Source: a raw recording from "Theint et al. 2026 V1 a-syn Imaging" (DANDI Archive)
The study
Lewy body dementias involve alpha-synuclein aggregates in cortical neurons and impaired visual perception. The authors inject primary visual cortex (V1) of Thy1-jRGECO1a mice with alpha-synuclein pre-formed fibrils, which seed aggregates, or a control solution, then image the awake mice through a cranial window over the following months.

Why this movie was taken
It is one of many recordings of spontaneous or grating-evoked activity, and was not chosen for what it shows. The awake, head-fixed mouse faces a black screen, 1 month after injection; the file does not say which injection it got. The field is in upper layers of V1. Left: fluorescence of jRGECO1a, a red calcium indicator that brightens when neurons and their processes fire; it does not report aggregates. Right: rise above baseline (dF/F, 0 to +80%, against each pixel's 30th percentile in this clip); faint flickering grain is photon noise. The clip is a 59.6 s excerpt of a longer recording (10 Hz), four raw frames averaged per frame (0.4 s each), so fast events are blurred. Frames were rigidly aligned, but motion in depth remains; bleaching is uncorrected. Pixels are 1.1 µm. No stimulus times are given.

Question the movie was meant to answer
What does spontaneous activity of V1 neurons look like at this stage, and does alpha-synuclein pathology affect it?

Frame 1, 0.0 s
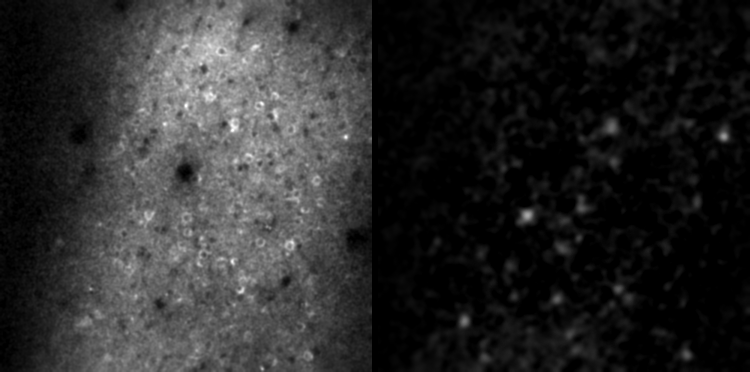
Pyramidal neurons in the upper layers of V1, probably layer 2/3, are mostly quiet here, with only a scattered few active. Many cell bodies appear as rings because jRGECO1a fills the cytoplasm and is largely kept out of the nucleus. The diffuse glow between them is neuropil, the dense mesh of dendrites and axons. The larger dark discs are probably blood vessels passing through the plane, and the small dark spots unlabelled cells or capillaries. The dim flank may lie in the shadow of a surface vessel or the window edge, so silence there means little.

When a neuron spikes, calcium enters through voltage-gated channels and the indicator brightens, then fades as calcium is pumped out. With a black screen, firing should come mainly from recurrent cortical input, thalamic drive and the animal's arousal. Seeded alpha-synuclein could disturb this by altering synaptic release or excitability, but this movie shows only activity, and the injection is unknown.

Roughly ten soma-sized spots stand above baseline, well separated, while the neuropil stays near its resting level. That fits sparse, unsynchronised firing, as is usual in awake upper-layer cortex. One frame cannot tell whether these cells have just fired or are already recovering.

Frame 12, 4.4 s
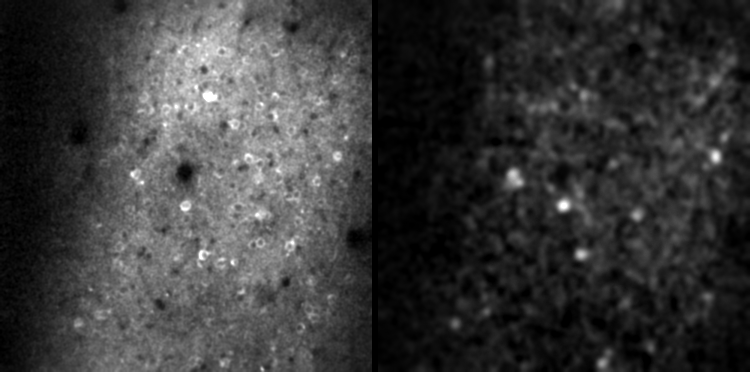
V1 goes from sparse, staggered firing to a brief burst in which many neurons are active together. The cells lit at the start have largely faded by 0.8 s, so their transients were short or already ending. A neuron on the far side from the dim flank then fires for about a second, and by 2.8 s the field is nearly silent. At 3.6 s about twenty scattered somata are up together, half of them strongly. By 4.4 s the brightest of these is fading, while a neuron just below the central vessel is near its peak and the neuropil has risen to about 12% above baseline.

Shared cortical input or an arousal change probably recruits them, but nothing here reports the mouse's behaviour. The tissue stays in register sideways at 4.4 s, so no movement is seen, although small depth motion could add to the neuropil signal.

One upper neuron, a dim ring at first, brightens from 1.6 s and stays bright, with dF/F reaching about 24% by 2.4 s. It is probably firing repeatedly. Whether alpha-synuclein contributes cannot be judged here.

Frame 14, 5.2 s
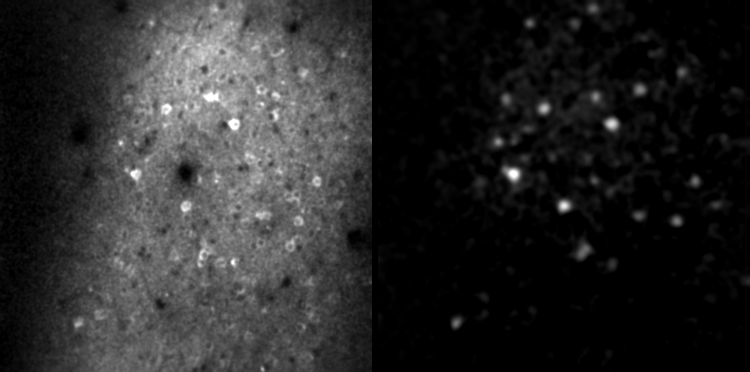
The burst hands over from one set of neurons to another as shared activity ends. At 4.8 s a neuron on the flank away from the dim edge fires strongly, nearly silent at 4.4 s and down by about half at 5.2 s, so its spiking was probably one brief volley. By 5.2 s several upper somata, weak or undetectable before, are active together. The neuron below the central vessel and the one to its upper left both dip at 4.8 s and rise again, consistent with renewed firing. The long-bright upper neuron dims, while its close neighbour stays active.

The neuropil glow falls from 13% to baseline by 5.2 s, most completely in the lower half, which probably marks the end of shared synaptic and axonal input. So fast a drop is possible because jRGECO1a in these Thy1 lines lost half its signal in about 0.11–0.18 s in V1 of anesthetized mice (PMC6181368). The quiet rings and vessels change only slightly more than usual, so depth motion is not needed, though a small shift cannot be excluded. Small co-active groups remain, which alone reveal nothing about pathology.

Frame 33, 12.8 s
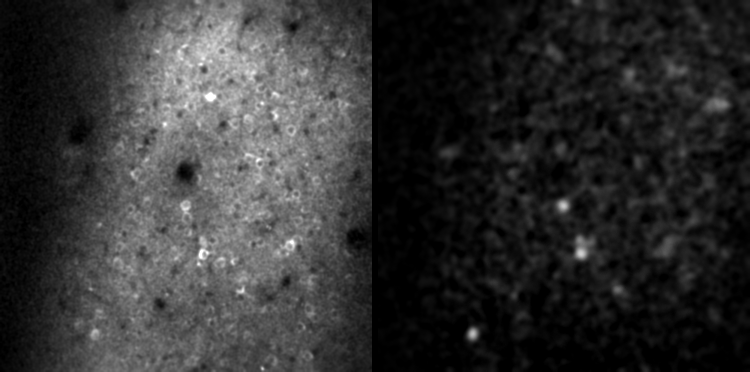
The burst ends, and V1 returns to sparse firing interrupted by one small group event. By 6.4 s most of the upper somata have faded, while a few neurons on the flank away from the dim edge stay active or rise, and by 7.2–7.6 s the field is almost silent. At 8.0 s about nine scattered neurons fire together as the neuropil rises, some very strongly. One flank neuron is up at 6.4, 8.8 and 11.2–11.6 s but not at 7.6 or 10.4 s, so it probably fires in repeated short bouts.

At 11.6 s a dozen or so scattered cells are active, fewer than in the burst. The neuron below the central vessel fires strongly at 12.0 s and is still lit at 12.8 s, when the small cluster beneath it lights too, as both did at 5.2 s. Shared input or mutual connections could re-engage them, but two coincidences are weak evidence.

The neuropil glow returns at 9.6–10.4 s with few active somata, so it may be subthreshold input, axons from elsewhere or depth motion. The long-bright upper neuron dims to a hollow ring at 7.6 and 10.8 s and is about 12–16% above baseline again by 12.4–12.8 s. Its brightness therefore varies, which fits bouts of firing better than a fixed high baseline.

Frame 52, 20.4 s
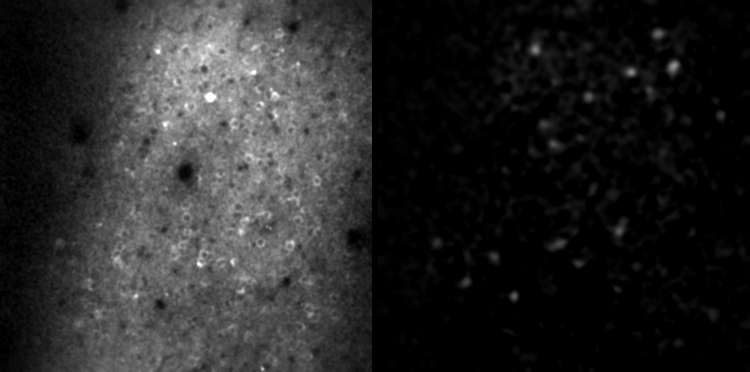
V1 passes through a group event of about 1.6 s, then a neuron firing almost alone, then a weaker rise. The neuron below the central vessel has gone by 14.0 s, when the field is almost silent. From 14.8 s several widely separated neurons fire strongly, and the event peaks at 16.0 s, when the neuropil reaches 12% and the upper soma below the vessel is strongly active again. Most have faded by 16.8 s. This fits shared input, although the quiet anatomy also changes abruptly at 14.8 s, so a slight plane shift may have come with the onset. At 17.6–18.0 s one neuron beside the vessel fires nearly alone, so strong firing here does not require a population event. A neuron between the vessel and the dim flank, bright at 15.2 s and undetectable at 18.0 s, fires strongly again at 19.2 s and is gone by 20.4 s, leaving a dozen weak cells, mostly in the upper half.

The neuropil rises again at 18.8–19.6 s with a dozen or more modestly active somata, so it again accompanies firing. The long-bright upper neuron dims to a hollow ring at 14.0 and 18.4–19.2 s and is bright again by 20.0 s. These slow swings weaken a steady high baseline: near-continuous firing with pauses would also raise its percentile baseline and hide dF/F.

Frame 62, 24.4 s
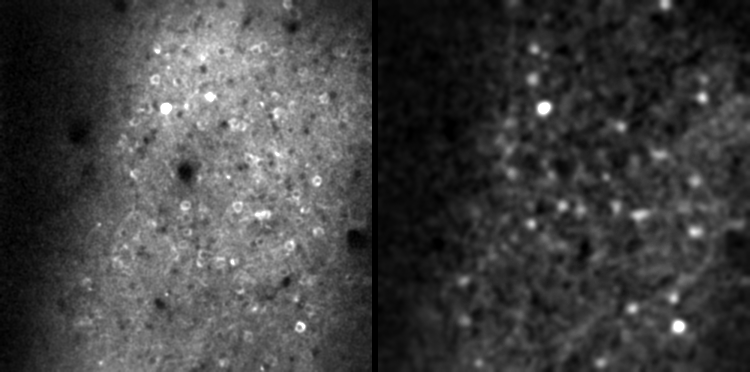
V1 shifts from sparse firing to its broadest group event since the one near 4 s. Until 22.4 s only a few neurons fire; one just beside the central vessel lights strongly at 21.6 s and is gone by 22.4 s. The neuropil then rises across most of the field by 23.2 s and reaches about 17% at 24.4 s, while different somata take turns. Of two upper somata lit at 23.6 s, the one nearer the long-bright neuron has faded by 24.4 s while the other stays active, and about nineteen somata are up. Two of these, one next to the long-bright neuron and one in the far lower flank, were nearly undetectable before 24.4 s, so they probably fired strong volleys.

Shared input, perhaps with arousal, could recruit the network; in other awake mice cortex-wide voltage rises with arousal (PMC11209646). No movement is recorded here. The tissue stays in register sideways, but the quiet anatomy departs from its usual pattern from 23.2 s, so the plane probably moved slightly in depth and may add to the neuropil rise and some turnover. The long-bright neuron is 20–28% above baseline at 20.8–22.4 s, dips as the event begins and partly recovers by 24.4 s, so it does not clearly join. Whether alpha-synuclein contributes remains unknown.

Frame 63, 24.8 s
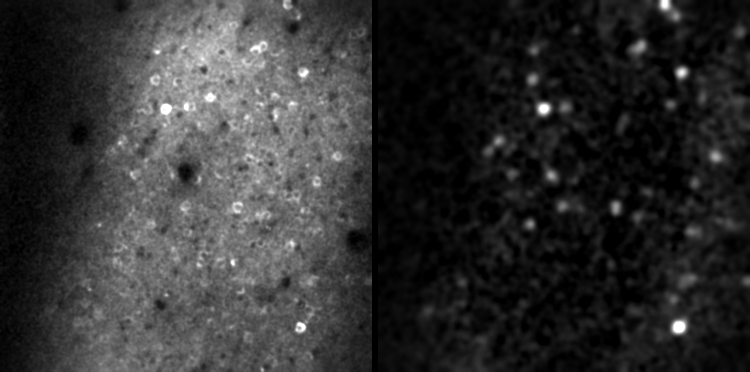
The group event breaks up within 0.4 s as shared activity ends in most of the field and firing passes to other neurons. The neuropil signal falls from 17% to 6%, lingering mainly along the flank away from the dim edge. Several somata there, such as the one just above the far lower neuron, fade sharply, while others in the upper field and beside the vessel brighten. The quiet rings and vessels match those of the previous frame as well as in any ordinary pair of frames. A new plane shift at this moment is therefore not indicated, although the plane already differs a little from its usual depth. The fall is compatible with the fast decay of this indicator, and the newly lit cells probably fired.

The far lower neuron brightens further, from about 95% to 130%, and the one next to the long-bright cell also rises slightly. With an indicator this fast, that means continued firing rather than slow clearance after one volley. Activity here changes hands between neurons instead of stopping everywhere at once.

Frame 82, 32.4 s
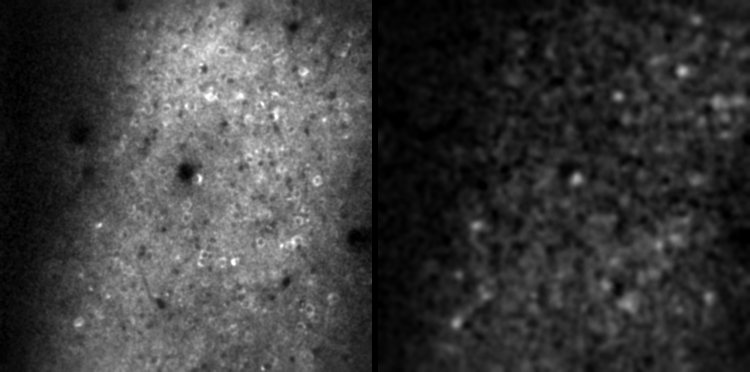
V1 falls from its group event back to sparse firing, passes through two weaker events, goes fully silent, and then the neuropil jumps. The far lower neuron and the one beside the long-bright cell taper over about 1.2 s and are gone by 26.0 s, probably as firing dwindles. Different cells then take turns: an adjacent pair and a neuron near the dim flank at 26.0 s, then one neuron nearly alone at 27.2 s, before near silence at 27.6 s. At 28.4 s about eighteen somata rise modestly with the neuropil. At 30.4 s one upper neuron fires strongly. At 31.2 s some sixteen somata are active, including two neighbours bordering the dim flank, which could mean shared input, but one coincidence cannot show it.

By 32.0 s no soma is active and the neuropil sits about 9% below its usual baseline, the quietest moment so far. By 32.4 s it has jumped to 14% above, most strongly in the lower half, with about a dozen moderately active somata. The quiet anatomy changes unusually between these two frames, so depth motion probably contributes, although shared synaptic or axonal input is also likely.

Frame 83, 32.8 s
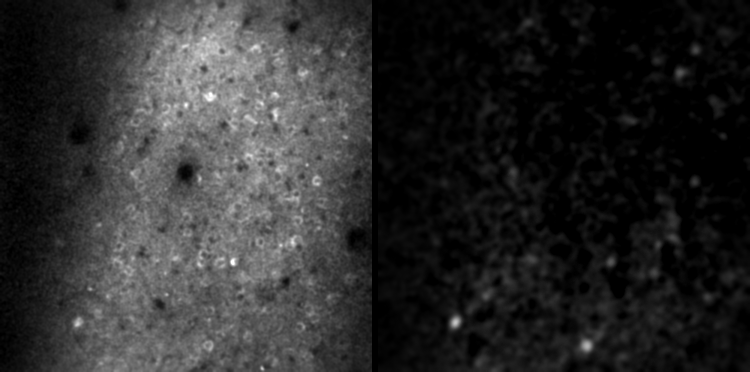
The neuropil glow of 32.4 s lasts only one frame: the signal falls from 14% to 3% within 0.4 s, most completely in the upper field. Brief shared input ending is one explanation, since this indicator decays fast enough. The preceding jump came with an unusual change in the quiet anatomy, so a short movement in depth and back may have contributed. The fall itself does not bring an unusual anatomical change, so the two cannot be separated. The long-bright neuron is not a sign of plane change here, because it was already dim before the glow and is recovering gradually.

Two lower neurons stand out against the drop. The one near the dim flank, already active, brightens from about 30% to 54%, so it has probably fired. The other, near the bottom, goes from undetectable to about 54% as a clear ring, so it probably fired too, though coming into the plane cannot be excluded. Firing therefore continues in single cells while shared activity subsides.

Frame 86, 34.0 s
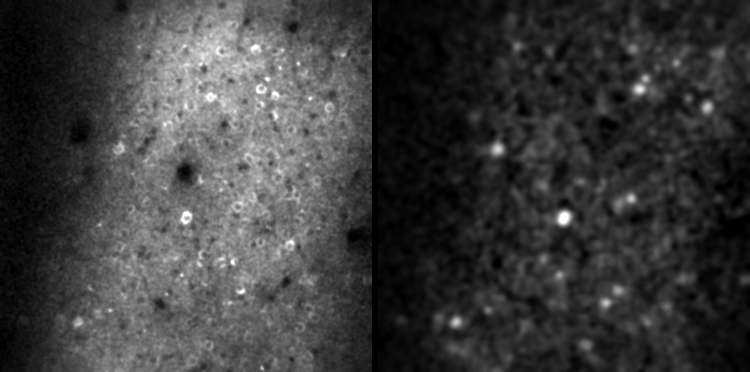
V1 goes from near silence into a new group event that builds over about 0.8 s. At 33.2 s the neuropil is back at baseline and both lower neurons have dimmed; the one near the bottom stays weak, so any strong firing there was brief. By 33.6 s scattered somata light on both flanks as the neuropil begins to recover. By 34.0 s about sixteen are active, including a close upper pair, and the neuropil has risen to about 14% across the field.

A neuron below the central vessel, faint at 33.6 s, becomes one of the strongest, a bright cytoplasmic ring around a dark nucleus, so it probably fired a strong volley. It is the lower of two adjacent somata at this spot. The upper one, which joined the events near 4, 12, 16 and 24 s, is silent now, so neighbours this close are not always recruited together.

The long-bright neuron dims as the event builds. It may pause in its firing, while the rising neuropil also lowers its contrast. The broad, simultaneous rise of neuropil and somata fits shared input.

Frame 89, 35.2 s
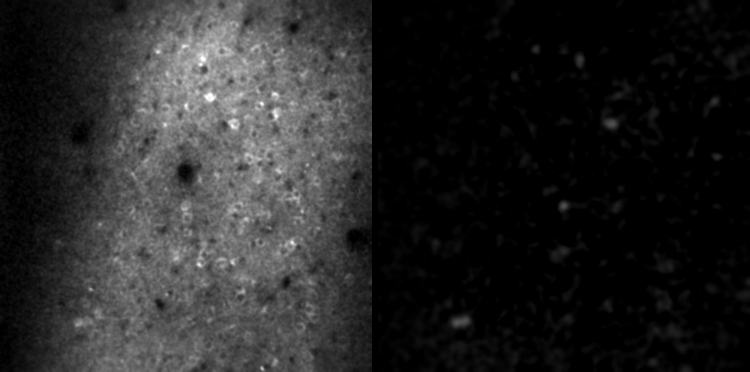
The group event proceeds as a quick succession of different neurons, then almost everything fades within 0.4 s. At 34.4 s the lower soma below the central vessel has faded, while two touching neurons on the side away from the dim flank fire strongly. By 34.8 s these are weakening and two upper neurons near the long-bright cell light, with another near the bottom edge. The upper soma below the vessel now fires strongly, about 0.8 s after its lower neighbour. The two adjacent cells therefore take turns here instead of firing together.

The neuron near the lower dim flank fades more gradually and stays lit at 35.2 s. Since the indicator clears within a few tenths of a second, this suggests tapering firing.

Neuropil and most other somata drop together at 35.2 s, from about 8% to baseline in the neuropil. Shared input probably ended. The quiet anatomy changes no more than usual, so depth motion is not needed to explain the drop. The upper soma below the vessel keeps a weak signal.

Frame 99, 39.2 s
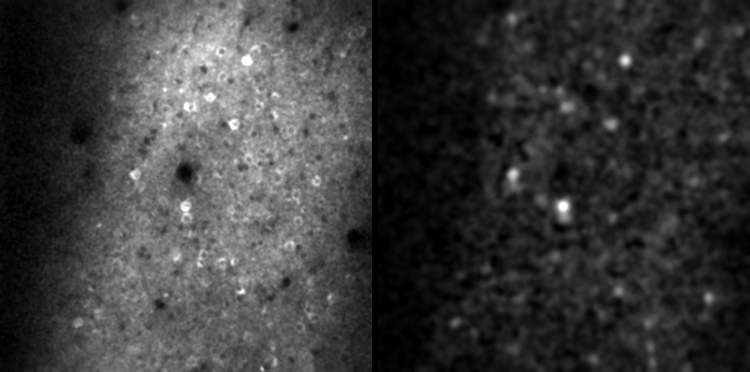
V1 passes through a small group event, near silence, then a stronger recruitment. At 36.0 s the upper soma of the pair below the central vessel fires strongly alongside several weaker cells. It is still bright at 36.4 s and gone by 36.8 s, so firing lasted less than a second. The neuron by the lower dim flank brightens again from 36.4 s, so it probably fired anew. One upper neuron fires very strongly at 36.8 s, other scattered cells are active at 37.2 s, and by 38.0 s the field is almost silent.

The neuron between the vessel and the dim flank is already active at 38.4 s, ahead of most others. At 38.8 s the same below-vessel soma fires strongly again with an upper neuron and the small cluster beneath. By 39.2 s its lower neighbour is weakly lit and the neuropil has reached about 13%. The return of this soma supports repeated recruitment of one cell.

The long-bright neuron dims and looks more ring-like at 38.8–39.2 s while the quiet anatomy keeps its usual pattern. A pause in its firing is therefore more likely than a plane change, and the recruitment need not be inflated by depth motion.

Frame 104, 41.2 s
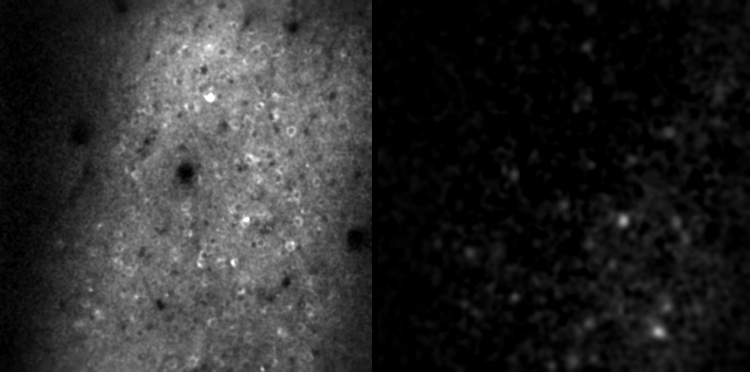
The recruitment peaks at 39.6 s and breaks up within about a second, leaving brief firing in different neurons. The lower soma of the pair below the central vessel, only weakly lit at 39.2 s, becomes intense while its upper neighbour stays bright. The two are therefore separate cells active together with a short offset, which fits shared input or mutual connections. The neuron between the vessel and the dim flank peaks then too, as the intense upper neuron fades.

By 40.4 s the pair and flank neuron are nearly gone, consistent with firing that stops within a few tenths of a second. At 40.8 s a different neuron, on the side away from the dim flank, fires strongly with a few weaker cells near the lower dim flank. It has almost vanished by 41.2 s, down to about a fifth, as the fast decay of the indicator allows, while two others in the lower field stand out.

The neuropil is then almost dark in the upper half and lingers at about 7% in the lower half. The long-bright neuron is bright again. The quiet anatomy is close to its usual pattern, so this looks like a real, spatially uneven decline in activity and not a plane change.

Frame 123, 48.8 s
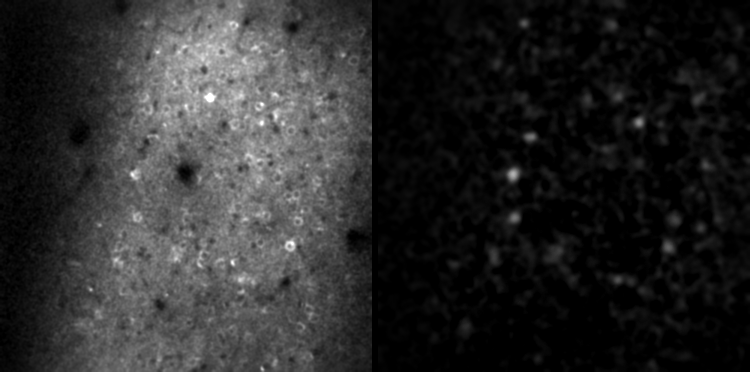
V1 runs through small group events with different members and different places, falls nearly silent, then returns to weak, scattered firing. At 42.4 s an upper neuron fires strongly, and both somata of the pair below the central vessel are lit; the lower one alone is stronger at 42.8 s. By 43.6 s the pair has faded while the upper neuron's neighbour joins and then peaks at 44.0 s, when about sixteen cells are active. By 44.8 s both upper cells are gone, and the lower soma of the pair is active without its partner, alongside others farther from the dim flank. The pair is thus not locked, whatever input it shares.

At 45.6 s the neuropil and many somata rise in the lower half, to about 17%, while the upper half stays at 2–3% apart from one strongly active neuron. Input can therefore be regional.

The neuron between the vessel and the dim flank fires very strongly at 46.0 s, remains strong in the near silence at 46.4 s, is undetectable at 47.2–48.0 s and is strong again at 48.4–48.8 s. This fits repeated short bouts that need no population event. The quiet anatomy is ordinary during the gap, so depth motion is an unlikely cause.

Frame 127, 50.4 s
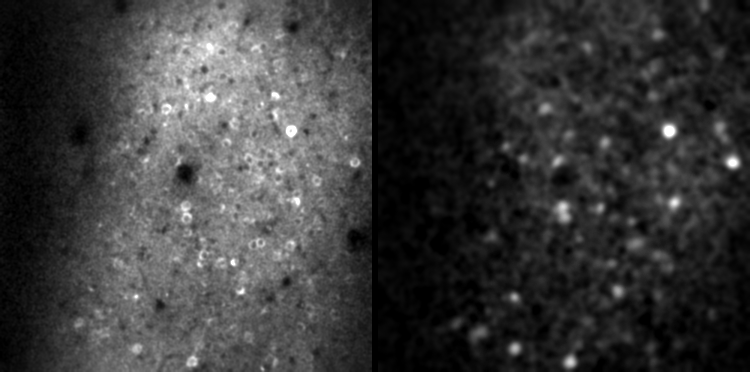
V1 builds from sparse firing into a broad group event over about 1.2 s, with different neurons recruited in turn. By 49.2 s the neuron between the vessel and the dim flank has faded, ending another short bout, while two lower neurons light. At 49.6 s a close cluster of four somata, on the vessel's side away from the dim flank, and two lower neurons are active. One cluster member strengthens by 50.0 s as others fade, so these neighbours may share input without firing in lockstep.

By 50.4 s two neurons on the far flank become intense, having been nearly undetectable, and both somata of the below-vessel pair light together again. Such joint frames are still few, so shared input to the pair remains only a possibility. A small cell or process against the vessel wall also brightens, while a lower neuron bright until 50.0 s stops.

The neuropil rises steadily from about 5% to 12%. The quiet anatomy matches between frames better than usual at 50.4 s, and the long-bright neuron stays bright, so most of this recruitment is probably real firing and shared input.

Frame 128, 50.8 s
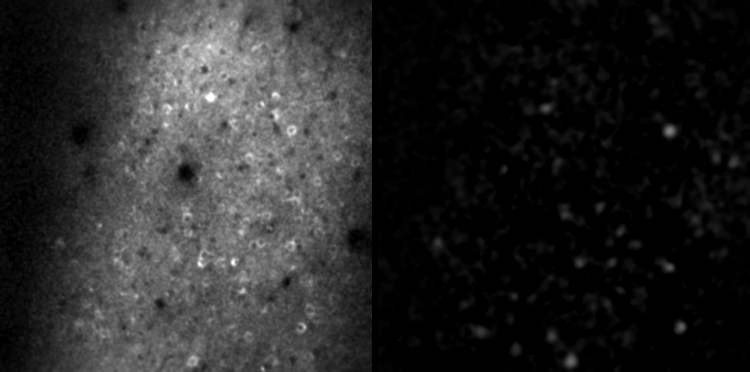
The group event collapses within 0.4 s, which fits a real and nearly field-wide end of firing read out by a fast indicator. The neuropil falls from 12% to baseline everywhere, and most somata fade with it, including both of the pair below the central vessel. Of the two intense far-flank neurons, one keeps about half its signal in a clear ring, so it probably fired a little longer. The other drops to about a fifth. That is within the range for an indicator whose signal halved in about 0.11–0.18 s in V1 of anesthetized mice of these Thy1 lines (PMC6181368). Its faint ring remains visible, as it was before the volley, so it did not leave the plane.

A lower neuron on that flank now appears as a distinct ring with modestly raised dF/F, having been undetectable, so it may have fired. The neuron at the bottom edge fades but remains lit.

The quiet rings and vessels change only slightly more than between ordinary frames. A small depth shift may add to the drop, but it need not be the main cause.

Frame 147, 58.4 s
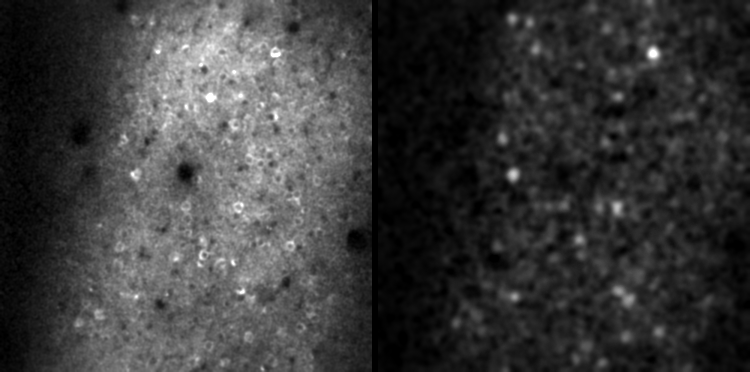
V1 falls almost silent after the group event, neurons then fire mostly alone, and a broad neuropil rise follows. By 52.0 s the far-flank and bottom-edge neurons have lost their signals, as expected once calcium is cleared. At 54.4 s the neuron between the vessel and the dim flank fires very strongly with a few upper cells while the neuropil stays low. It is faint at 56.0 s and active from 56.4 s to 58.4 s, adding to the evidence for repeated bouts that need no population event. High in the field, one neuron fires strongly at 56.8–57.2 s and a close but distinct neighbour at 58.4 s.

The neuropil climbs over about 2.4 s to 13% across the field by 58.4 s, with scattered, mostly modest somata. The quiet anatomy keeps its usual pattern during the last of this rise, so shared synaptic or axonal input is the likelier source.

The long-bright neuron is a dim ring at 52.0 s and almost disappears at 53.2–54.0 s. The quiet anatomy also shifts for that second, so the plane probably moved slightly in depth, without any neuropil rise. The neuron is bright again by 58.4 s, and its dimming is not tied to group events.

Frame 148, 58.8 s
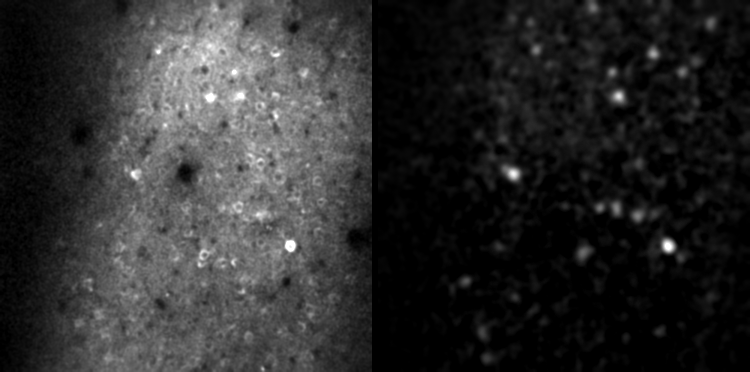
The broad neuropil signal collapses within 0.4 s, from 13% to 3%, while a few neurons remain or become strongly active. One neuron on the side away from the dim flank, a ring with almost no dF/F at 58.4 s, becomes the brightest soma, so it probably fired a strong volley. Its dark nucleus is no longer distinguishable because the soma is bright enough to saturate the picture.

The neuron between the vessel and the dim flank stays strong, consistent with continued firing. A soma some 30 µm from the long-bright cell, weakly active before, rises as the intense neuron high in the field fades, so activity is changing hands instead of stopping.

The neuropil falls most completely in the lower half, where a close pair of somata also fades. The quiet anatomy is unchanged across this step, so the drop probably reports shared synaptic or axonal input ending. That supports the reading of the rise before it as shared input, though a small depth shift cannot be ruled out.

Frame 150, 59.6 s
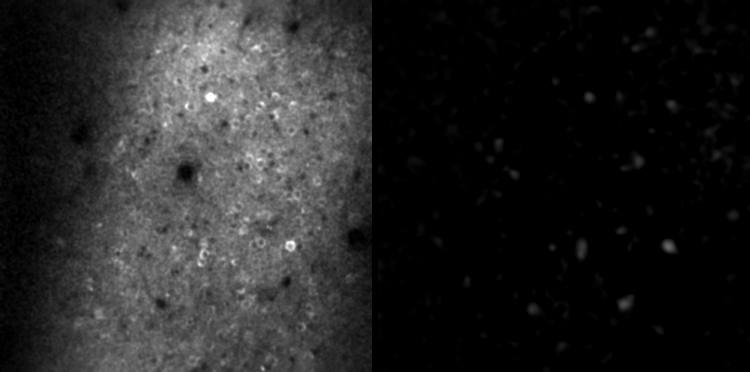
V1 finishes the excerpt by falling almost silent, as the last strongly active neurons fade and only weak, scattered signals remain. By 59.2 s the neuron between the vessel and the dim flank and the upper soma that rose at 58.8 s have dropped sharply, while a few others, including an upper neuron and an adjacent pair farther from the dim flank, are modestly lit. These fade by 59.6 s, as the remaining neuropil signal in the upper field also disappears. Calcium clearance once firing stops is enough to explain this with so fast an indicator.

The neuron brightest at 58.8 s dims, then partly recovers at 59.6 s as a crisp ring around a dark nucleus, so it may have fired again. The ring returns because the soma no longer saturates the picture, not because the plane has moved.

The below-vessel pair is silent; a faint signal remains only in the small cluster beneath it. Overall, V1 alternates sparse firing with brief group events of changing membership; without a control comparison or known injection, no alpha-synuclein effect can be inferred.

